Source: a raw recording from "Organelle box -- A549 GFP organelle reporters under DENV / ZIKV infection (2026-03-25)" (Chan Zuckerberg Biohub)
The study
Live A549 human lung adenocarcinoma cells, each well carrying one GFP-tagged organelle marker (NPM1, H2BC21, ACTB, SLC3A2 or G3BP1), were imaged in 3D every 6 h on a spinning-disk confocal, in dengue-infected, Zika-infected and two uninfected wells. With this marker there are 9 dengue fields (well C2), 9 Zika fields (D2) and 16 uninfected fields (A2, B2).

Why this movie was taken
It is one dengue field from well C2, part of a collection for comparing organelles and cell shape across conditions; it was not chosen for what it shows. Left: GFP-tagged H2BC21, a chromatin marker, as a maximum projection that may not span the whole cell depth (gamma 0.7, fixed contrast, brightest parts may saturate). Right: label-free phase of the same field, one plane, reconstructed from brightfield. Scale 0.353 µm per pixel. Only 4 frames, at 0, 6, 12 and 18 h after the first; filming began a few hours after virus was added, dose not given. No channel reports which cells are infected. Cells may move, divide or detach unseen between frames; bleaching, drift and focus are uncorrected. Fields of one well may overlap and are not independent replicates.

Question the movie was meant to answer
Over 18 h in a dengue-infected well, what, if anything, changes in the number, shape, brightness and chromatin texture of the nuclei and in the appearance of the cells in phase, and does it differ from uninfected or Zika wells?

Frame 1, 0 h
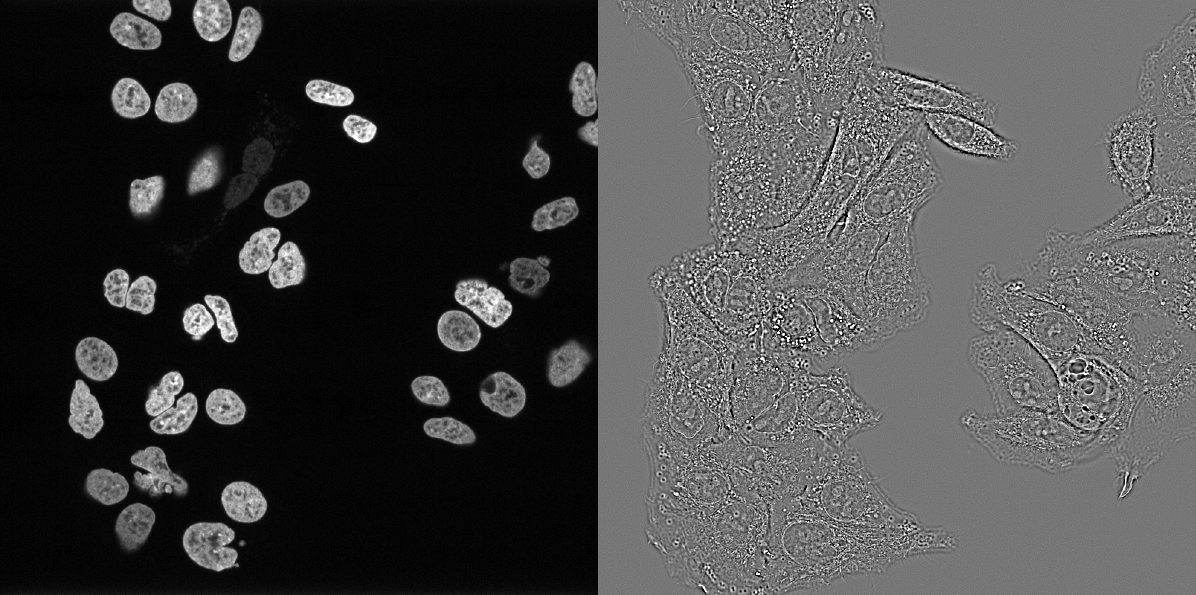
These are A549 lung carcinoma cells growing as flat epithelial islands with open space between them. GFP-H2BC21, a core histone, packs into nucleosomes, so its signal maps chromatin: brighter foci and rims are probably compact heterochromatin, and the dark holes are mostly nucleoli. Dengue replicates on ER membranes in the cytoplasm, so nuclear change could come indirectly, through stress, interferon signalling, cell-cycle arrest or death. A direct route is also possible: in infected liver cells dengue capsid enters the nucleus, binds core histones including H2B and disrupts nucleosome formation [PMC3164731]. The experiment asks whether such changes appear, without showing which cells are infected.

At this point the population looks largely intact. About 40 nuclei are in interphase, with textured chromatin and no clear mitotic figure, and most cells are spread and attached. Two spindle-shaped cells at an island edge have small, bright nuclei, as expected if chromatin is more concentrated in less spread cells. Several nuclei are lobed, notched or tightly paired, and a few have small satellite bodies, probably micronuclei or blebs. Similar shapes occur in uninfected fields, so they cannot be assigned to dengue. One adjacent pair is very dim, with faint cytoplasmic specks, probably reflecting low reporter expression; it lies in a cell already drawn out between its neighbours. In the smaller island, one cell holds large round vacuoles beside an indented nucleus, suggesting stress or an engulfed neighbour.

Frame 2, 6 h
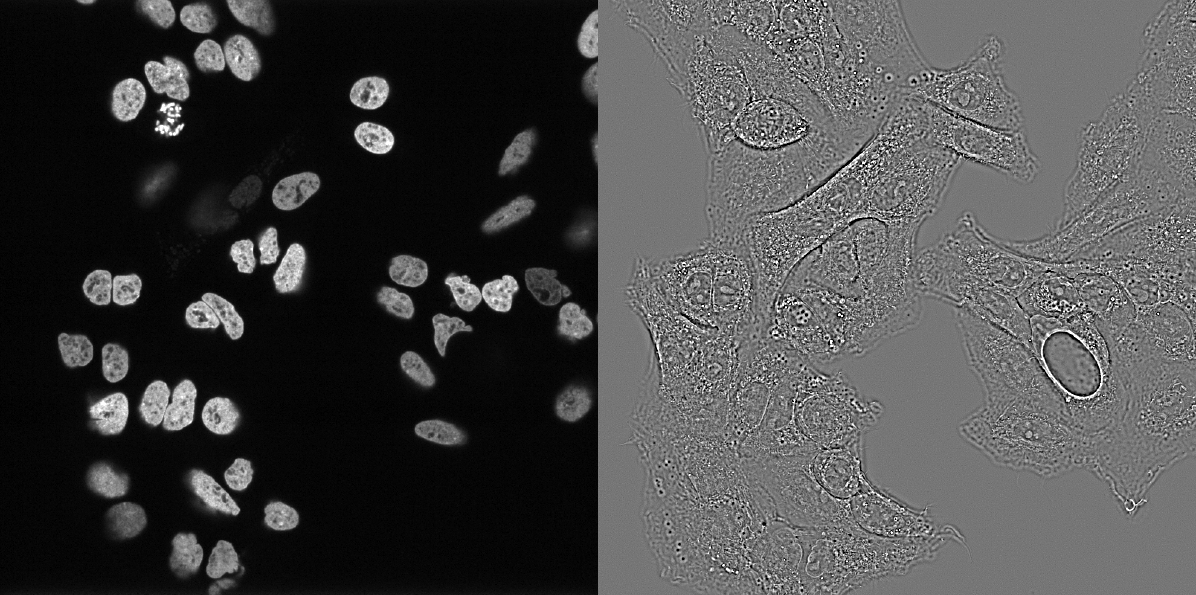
The population is growing and spreading, with no clear sign of widespread death. Cells on both sides of the gap have advanced, and a broad lamella from the smaller island now touches the large one, so the two islands have met. Cell cover rises from about 62 to 70% of the field.

In the large island, one cell has condensed its chromatin into a compact cluster of bright, separate bodies. It sits in a sharply outlined, unblebbed cell, so this is probably prometaphase rather than apoptotic fragmentation; a lobed interphase nucleus lies against it. Nuclei rise from about 40 to 50, probably through unseen divisions plus cells entering the field. The bright multilobed nucleus in the small island has apparently given way to the two bright, lobed nuclei near its place, whose combined histone signal about equals its own. That fits a division, or two overlapping nuclei moving apart.

The vacuolated cell there now appears to hold one large, smooth vacuole, roughly 25 by 15 µm, probably from fusion or swelling of the earlier ones, with its nucleus squeezed into a crescent. The chromatin-free interior makes an intact engulfed neighbour less likely; one such cell cannot be attributed to dengue.

The two spindle cells have flattened and their nuclei are rounder, the smaller growing from about 95 to 130 µm². One has dimmed relative to the population, as spreading would predict, but the other remains the brightest. Chromatin texture elsewhere is broadly unchanged.

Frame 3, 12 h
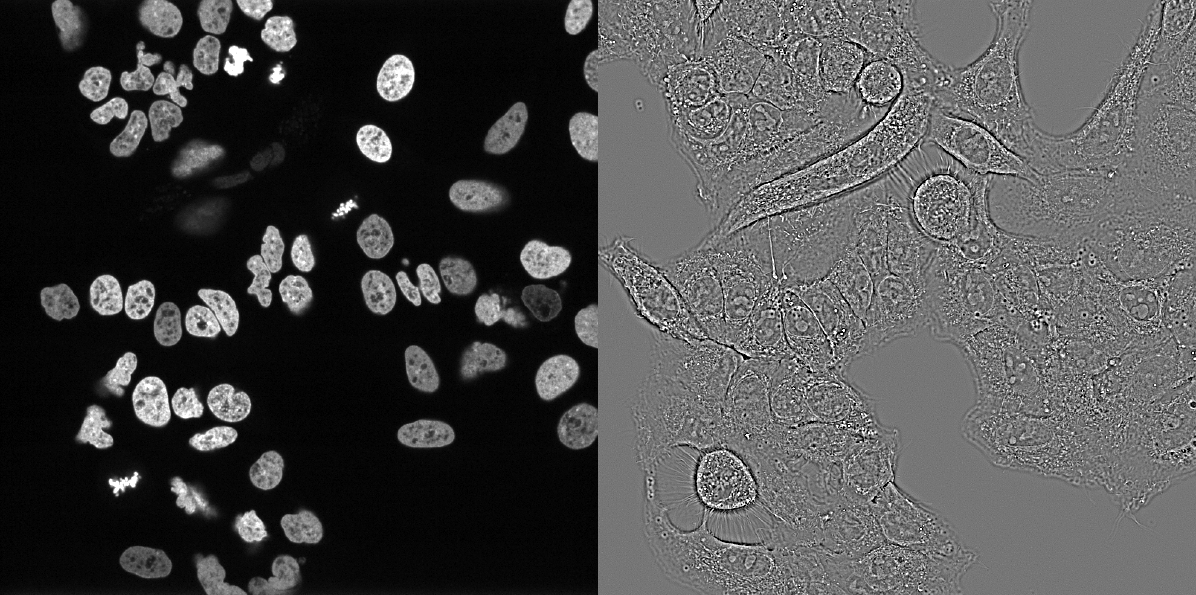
The cells are dividing actively. Four compact mitotic chromatin masses are present, against one at 6 h. Two are elongated and fit late prometaphase or metaphase seen edge-on, and their bodies have pulled in while fine radiating retraction fibres keep them anchored. This looks like mitotic rounding rather than apoptosis, as neither cell is blebbed. The other two masses lie in touching, similarly sized cells about 14 µm wide, clearly smaller than the two fibre-anchored cells (about 20 µm). They may be sisters late in division, which would make three mitoses rather than four, although their masses look unequal. Nuclei rise to roughly 65, probably through unseen divisions plus immigration. One snapshot cannot separate brisk cycling from mitotic delay.

The contact between the two islands has broadened into a continuous bridge as cells spread. The cell with dim nuclei, elongated from the start, has narrowed into a thick, sharply bordered spindle with its nuclei lying along its axis. The two bright nuclei of the former spindle cells have enlarged and each holds clearly more histone signal than at 6 h, as expected if they are replicating DNA before division. The giant vacuole is gone; a broad, notched nucleus nearby may be the former crescent relaxing after the vacuole emptied or collapsed.

Several nuclei are irregularly lobed, some near the earlier prometaphase cell, but a lobed nucleus was already beside it at 6 h and their ancestry is untraceable. Interphase texture is broadly preserved, with no clear dengue-specific effect.

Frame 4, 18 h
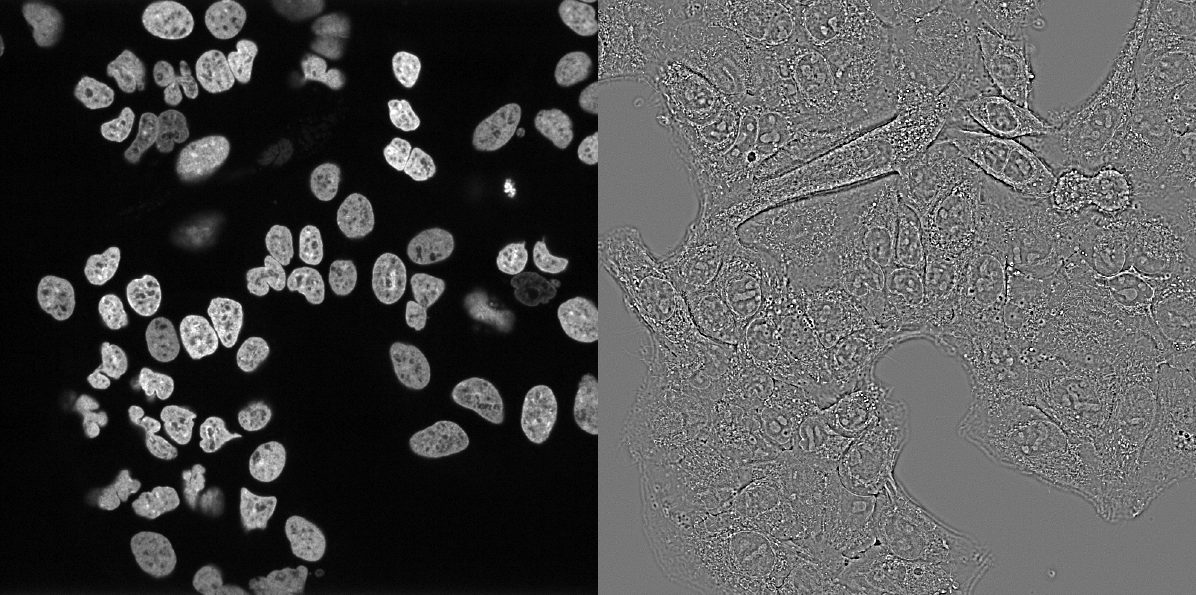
The divisions caught at 12 h have ended, and the cells have returned to interphase. Neither rounded, fibre-anchored cell remains: flat cells with decondensed nuclei now occupy both sites, which argues against prolonged mitotic arrest there, although daughters cannot be matched with certainty. Nuclear bodies now number roughly 75 and cells cover about 83% of the field, so net growth continues.

The two brightest nuclei have apparently given way to four smaller, similarly bright ones, probably their daughters; the four together carry about as much histone signal as the two did at 12 h. Because both stayed above the population median as they spread, higher reporter expression now explains their brightness better than the compaction suggested at 0 h.

One rounded, two-lobed cell may be in cytokinesis, but only one lobe holds bright condensed chromatin and the other just a faint haze. The bright set is smaller than the 12 h plates, as one daughter set should be. Its sister may lie out of focus; uneven segregation or early death is also possible.

The dim cell stays elongated. Elsewhere chromatin texture and nucleoli persist, without widespread pyknosis or detachment. Irregular outlines are now commoner, about 30% of measured nuclei against 9% at 0 h on a crude criterion that also catches some touching pairs. A second dengue field does not show this rise and one uninfected field partly does, so it is a feature of this field rather than evidence of a dengue effect.

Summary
A549 cells grow as adherent islands and divide by condensing chromatin, rounding up on retraction fibres and respreading. GFP-H2BC21 reports chromatin packing throughout. At 0 h there were about 40 nuclei, none clearly mitotic. At 6 h one cell was probably in prometaphase. By 12 h there were four condensed masses, two in rounded cells anchored by fibres and two in adjoining cells that may be sisters. By 18 h flat interphase cells occupied both fibre-anchored sites, and one two-lobed cell held condensed chromatin. Nuclear bodies rose to about 50, then 65, then roughly 75. Unseen division and immigration probably both contributed, while nuclear lobes may inflate the counts. The islands first touched by 6 h and were broadly joined by 12 h, leaving a notch of bare substrate; cell cover rose from about 62 to 83%. Two bright spindle-shaped cells flattened, gained histone signal by 12 h and apparently divided by 18 h. The dim cell, elongated from the start, narrowed into a thick spindle by 12 h and stayed that way. One cell carried a giant vacuole at 6 h that was gone by 12 h.

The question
The movie answers this partly. Nuclear number roughly doubled across the four frames. Mitotic figures peaked at 12 h, but one snapshot every 6 h cannot give a mitotic rate. Interphase nuclei kept their foci and nucleoli from 0 to 18 h, with no consistent shift in median texture or brightness. In phase, cells became more crowded without widespread rounding, blebbing or detachment. Irregular nuclear outlines rose from about 9 to 30% on a crude criterion. Compared with three uninfected fields, one Zika field and a second dengue field, growth was similar: nuclear counts rose about 1.9-fold here, 1.6-2.0-fold in uninfected fields and 1.7-fold in the other two. Median texture overlapped, mitoses appeared in every field, and cell cover rose in all. The rise in irregular outlines was absent from the second dengue field (17 to 11%), while one uninfected field went from 5 to 23%. So no dengue-specific change is detectable, but with so few fields, and infection that could be sparse, early or invisible to this marker, a small effect is not excluded. A lack of visible change does not rule out infection: in other work, A549 cells that were all infected with dengue 2 looked like mock cells at 28 h, although several mitotic proteins had fallen [PMC3966871].

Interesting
1. Mitotic errors may be generating lobed nuclei. Lobed nuclei lay near the 6 h prometaphase site at 12 h, and the two-lobed cell at 18 h showed bright chromatin on only one side. Confidence is low: a lobed nucleus already touched the mitotic cell at 6 h, ancestry is untraceable, a sister set could be out of focus, and uninfected fields also contain lobed nuclei. Test with 3-5 min z-stacks, lamin B1 and centromere labels, and a viral antigen stain, in infected and uninfected wells.

2. One cell apparently turned several vacuoles (0 h) into one roughly 25 by 15 µm (6 h), which then disappeared by 12 h. The sequence is fairly convincing, but its cause is unknown: macropinosome or endolysosome fusion, or remains of an engulfed cell. Test with fluid-phase dextran, LAMP1 and PIKfyve perturbation.

3. The dim cell, apparently with two or more nuclei, was elongated at 0 h and a narrow spindle at 12 and 18 h, while its neighbours spread and divided. It might be stressed, senescent or simply squeezed by crowding; this is a guess. Test with p21, viral antigen and actomyosin staining, tracking it for longer.

